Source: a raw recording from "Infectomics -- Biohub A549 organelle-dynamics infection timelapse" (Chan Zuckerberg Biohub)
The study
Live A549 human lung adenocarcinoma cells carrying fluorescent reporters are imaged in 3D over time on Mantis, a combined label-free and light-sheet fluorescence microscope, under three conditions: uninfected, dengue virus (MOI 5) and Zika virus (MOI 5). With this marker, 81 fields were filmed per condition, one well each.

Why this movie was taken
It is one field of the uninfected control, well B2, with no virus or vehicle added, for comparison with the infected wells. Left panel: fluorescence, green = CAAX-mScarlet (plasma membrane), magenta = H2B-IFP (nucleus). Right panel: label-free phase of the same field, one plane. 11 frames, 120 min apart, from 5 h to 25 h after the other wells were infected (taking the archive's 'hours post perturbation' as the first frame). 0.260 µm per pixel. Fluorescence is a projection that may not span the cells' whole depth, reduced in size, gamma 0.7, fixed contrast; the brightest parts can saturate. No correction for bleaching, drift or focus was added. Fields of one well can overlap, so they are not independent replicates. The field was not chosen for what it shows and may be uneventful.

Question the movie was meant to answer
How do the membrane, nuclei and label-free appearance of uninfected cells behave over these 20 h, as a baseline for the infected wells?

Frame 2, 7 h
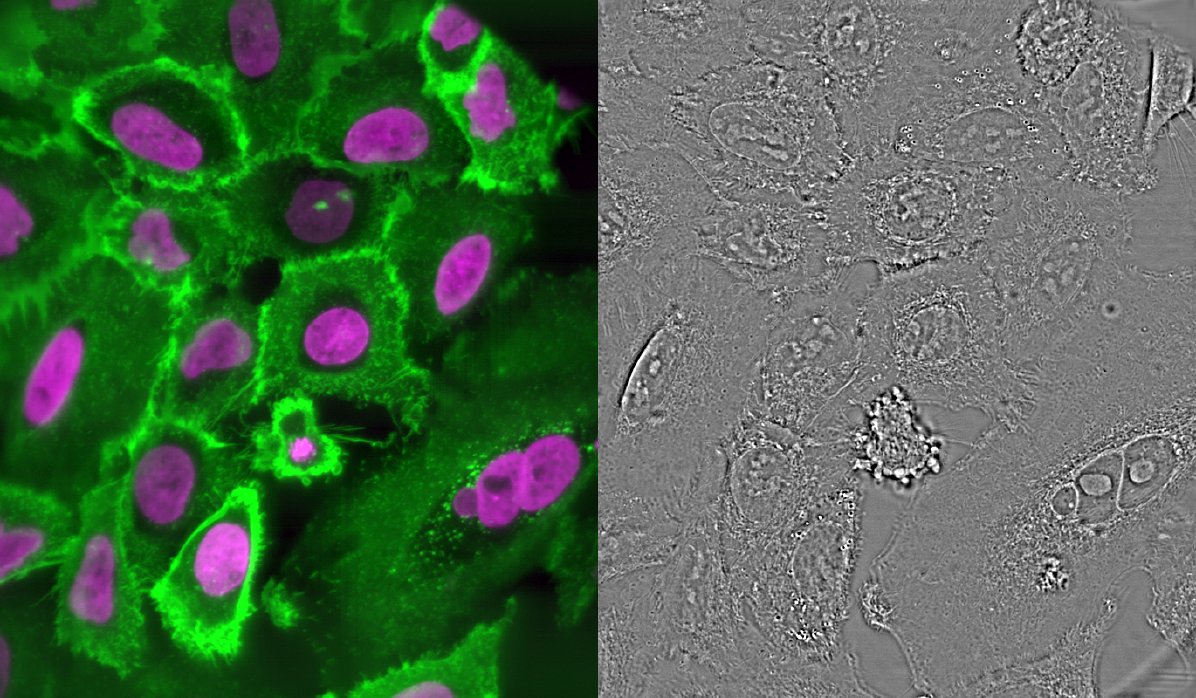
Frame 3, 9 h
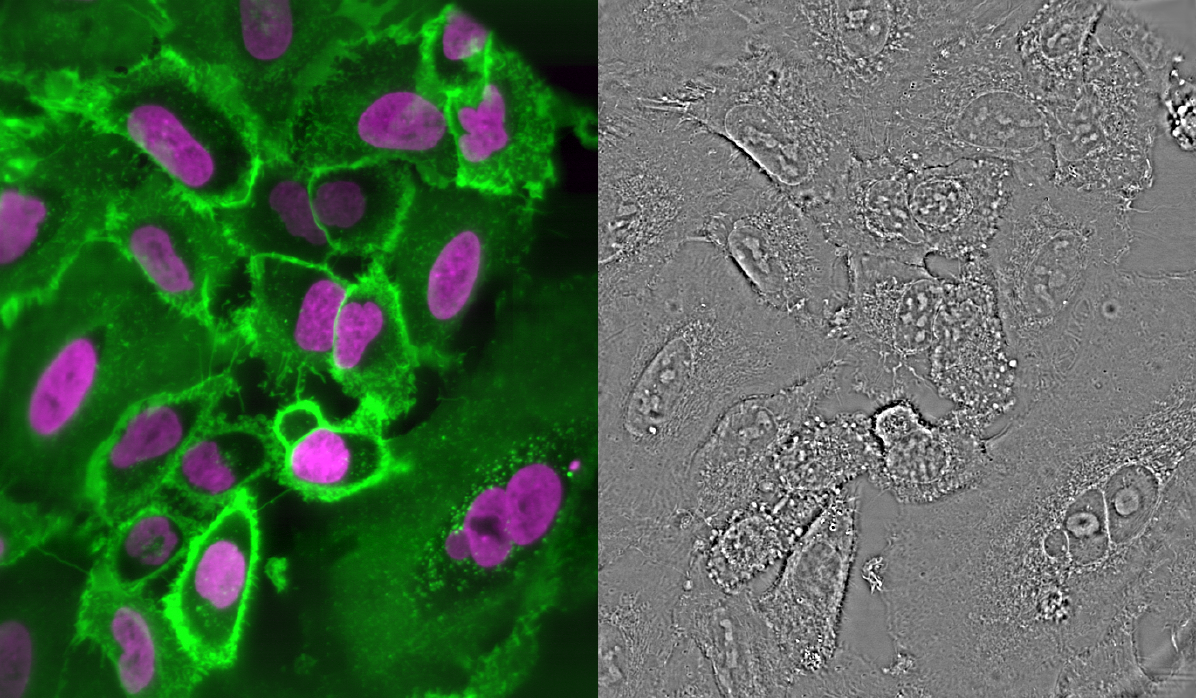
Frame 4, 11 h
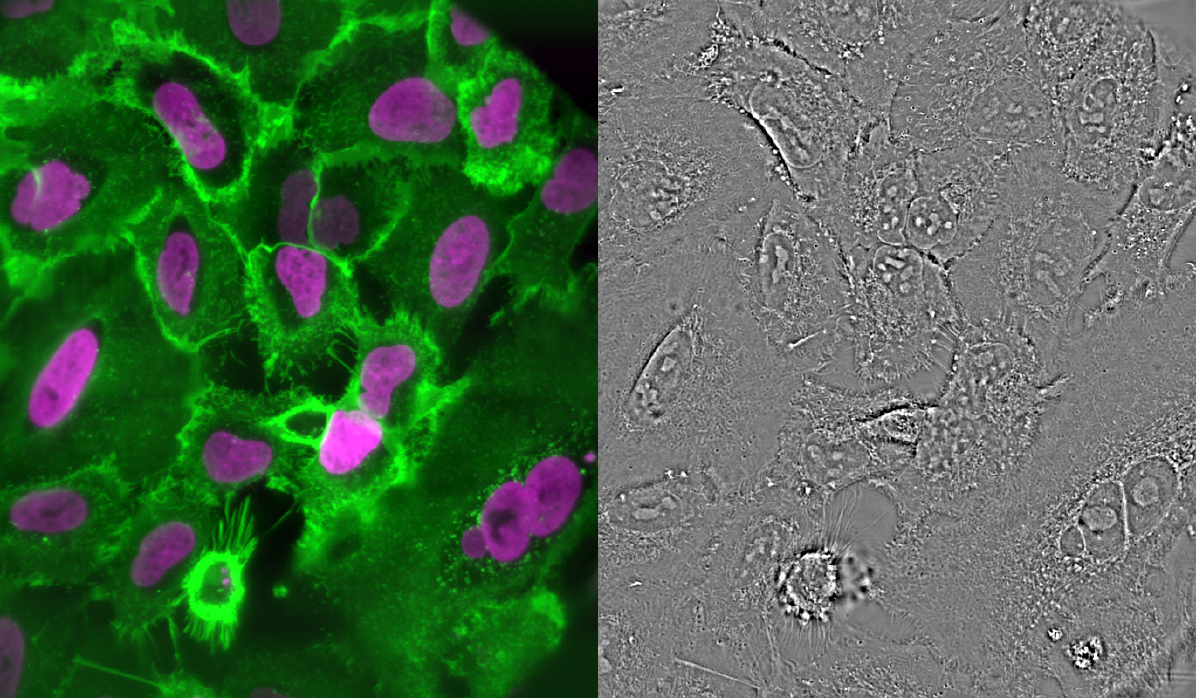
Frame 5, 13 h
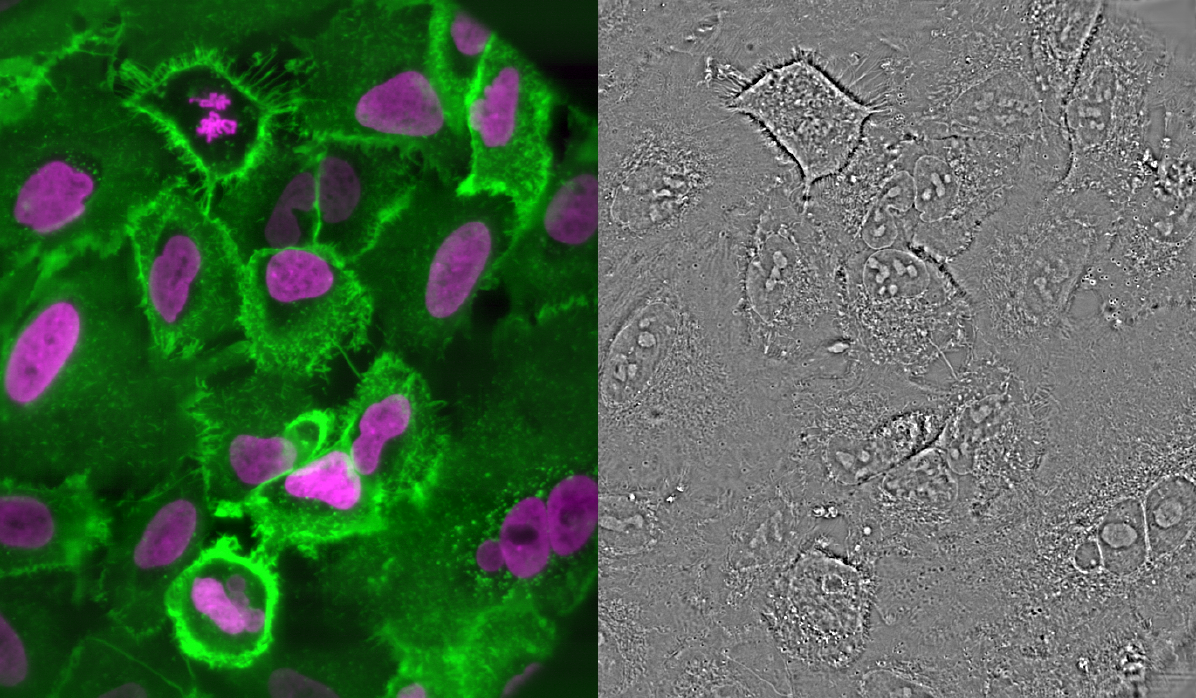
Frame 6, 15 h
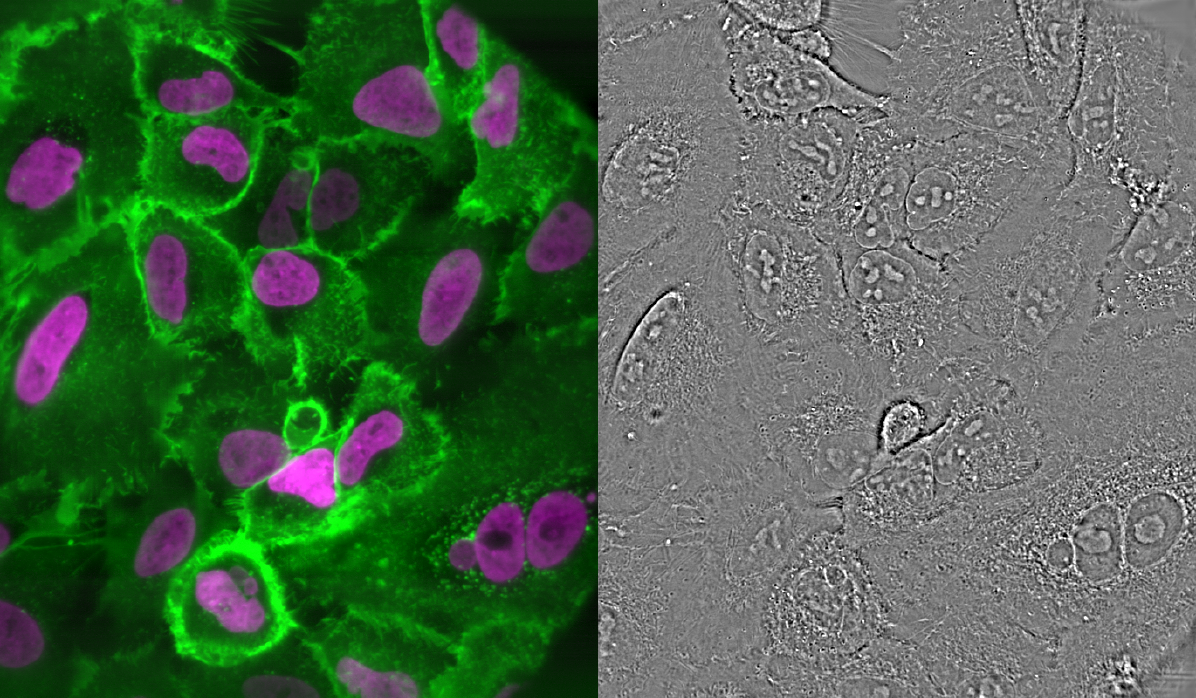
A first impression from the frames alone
An H2B-free cell fragment behaves like a small cytoplast for about 10 h, then collapses within one interval. Frames: the blebbing cell at 7 h has a chromatin lobe and an empty CAAX-lined lobe. The empty lobe stays beside the bright-H2B cell, narrows, closes into a refractile sphere by 15 h, stretches into a tethered spindle by 17 h, and is a granular cluster without H2B at 19 h. Known: cytoplasts without a nucleus can adhere and crawl for hours. Inference: an unequal or failed division left all the captured chromatin in one lobe, and the other kept its membrane and attachments until supplies or ATP ran out, or until its neighbours tore it. An uninfected cell would thus give a death-like phase signature without any nucleated cell dying.

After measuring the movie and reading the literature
Cell fragment without visible nucleus after a division
In one untreated lung cancer cell, a rounded, dividing-looking cell left a small body with no visible nucleus that kept its outline and moved for about eight hours before turning granular, but a nucleus outside the imaged depth has not been ruled out.

The test that would settle this, a full-depth stack of the nuclear marker, is not available. What follows rests on one event in projected images.

The object is real. A cell with a large bright nucleus at 5 h is rounded and blebbing at 7 h, with ragged condensed chromatin. Two hours later there is one bright nucleus with a small, closed, membrane-walled body against it. The body becomes a wedge, lies over a neighbour, rounds up, and by 17 h is a spindle with thin extensions. An overlapping field imaged separately shows the same sequence, so stitching did not make it. This is 1 body from at least 5 mitoses noticed in the main field, with none in four non-overlapping fields.

In the body the nuclear marker is about 4-6% of nearby nuclei in five frames, and phase shows no nucleus. The lumen is about 55-62 µm2. No second bright nucleus appears as a sister. At 7 h one tile catches two lobes with chromatin in one; the other catches a single oval with off-centre chromatin. A lopsided mitotic exit that cut off cytoplasm without chromosomes fits.

The projection could have produced the missing nucleus. In another uninfected field a plainly nucleated cell loses its nucleus from the projection while phase still shows the cell, and tall-cell lumens there have similar red signal. At 7 h most of the chromatin was not recorded. The body's red signal is low but slightly above cytoplasm. Weighing the chromatin failed: saturation, normal divisions that did not halve, and disagreement between tiles. I put a truly anucleate body at about 45% and a hidden nucleus at about 43%.

The described ending needs narrowing. At 19 h the body turns coarsely granular, but the textured object keeps its size (239, 281, 246 and 210 µm2 at 17, 19, 21 and 23 h) and is a bounded, elongated body at 21-23 h. Blebbing, death and rising out of the fluorescence slab are all possible. ATP loss and tearing by neighbours are untested. A nucleated neighbour dies there at 25 h.

The record has no paper. The nearest known result I opened is the blebbisome, a large anucleate blebbing vesicle formed by retraction (PMC11906356). A furrow without a spindle midzone is known after drug treatment (PMC3672163). What would be left as new is one spontaneous division giving such a body, followed over hours, if depth imaging confirms it has no nucleus.

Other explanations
1. Small daughter whose nucleus lies outside the fluorescence slab: about 43%. For: field 000007, where a cell goes from a full nucleus (frames 3-4) to partial (5), faint (6-7) and none (8) with the body still in phase; the lower-left cell of the main field shows almost no H2B when rounded at 11 h and a nucleus again at 13 h; most chromatin was unrecorded at 7 h; lumen red is slightly above cytoplasm. Against: H2B-poor in all five frames, including the 9-11 h frames when it lies level with the nucleated daughter; the lumen (about 60 µm2) is small beside the neighbour nucleus (2,946 px, about 199 µm2), so a sister nucleus would have to be compact. In the control cell the outline mostly faded with the nucleus, though rings with almost no H2B are seen there at 25 h.
2. Retraction remnant, bleb or blebbisome-like vesicle: about 8%. For: size, texture, tethers. Against: appears in the interval after the rounding, against the nucleated cell.
3. Vacuole or lamella loop of the bright cell: about 3%. Against: granular contents; later lies apart over a neighbour.
4. Identity swap between 9 and 15 h: about 1%. Against: one such object per frame, in both tiles.
The end state (blebbing, death, or rising out of the slab) is not separated by the data. A nucleated neighbour dies at the same place at 25 h, so that frame is not evidence about the fragment.

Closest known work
Nearest: PMC11906356 (opened, passages read): blebbisomes, large blebbing vesicles, average 10 µm and up to 20 µm, with organelles and no definable nucleus, active for days. Same: size, no visible nucleus, shape change. Different: they arise by one retraction event with a membrane nanotube, not at a division. Left as new, if the body is anucleate: origin at a spontaneous division and being followed hour by hour to a granular state, in 1 event.
PMC3672163 (opened, passages read): drug-induced monopolar cytokinesis in HeLa cells, a furrow without a spindle midzone. Different: drug-synchronised; passages read do not follow an anucleate product.
PMC4274116 (opened, passages read): unequal mass at cytokinesis; no anucleate daughter in the passages read.
PMC7500557, PMC12341899 (abstracts only): artificially enucleated cells keep some mechanics or migration.
PMC4508136 (abstract only): enucleation proposed as death in nanoparticle-treated cells; no division described.

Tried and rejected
Integrated H2B as a test of chromosome partition: uninformative. Frame 1 saturates (55-68% of pixels in the two brightest nuclei), H2B fades unevenly, and normal divisions did not halve reliably (centre cell 1643 before, 2345 summed over two daughters; top cell about 1292 before, 681 and 993 after). The bright nucleus kept 0.63 of its 5 h sum in the main field and 0.41 in the overlapping tile, so the two tiles disagree.
Ring search as a rate: rejected; it finds the known body in 4 of 5 frames per tile but also hits tall cells and gaps.
Red/green ratio as proof of no nucleus: rejected; body 0.085-0.131, tall-cell lumens 0.115-0.147.
Wall sharpness and absence of a nucleus in phase as proof: rejected as decisive; both also occur with tall cells in field 000007.
Dim nucleus left of the body at 9 h as the missing sister: unlikely (mean 0.28 against 0.71) but not traced through the 2 h gap.

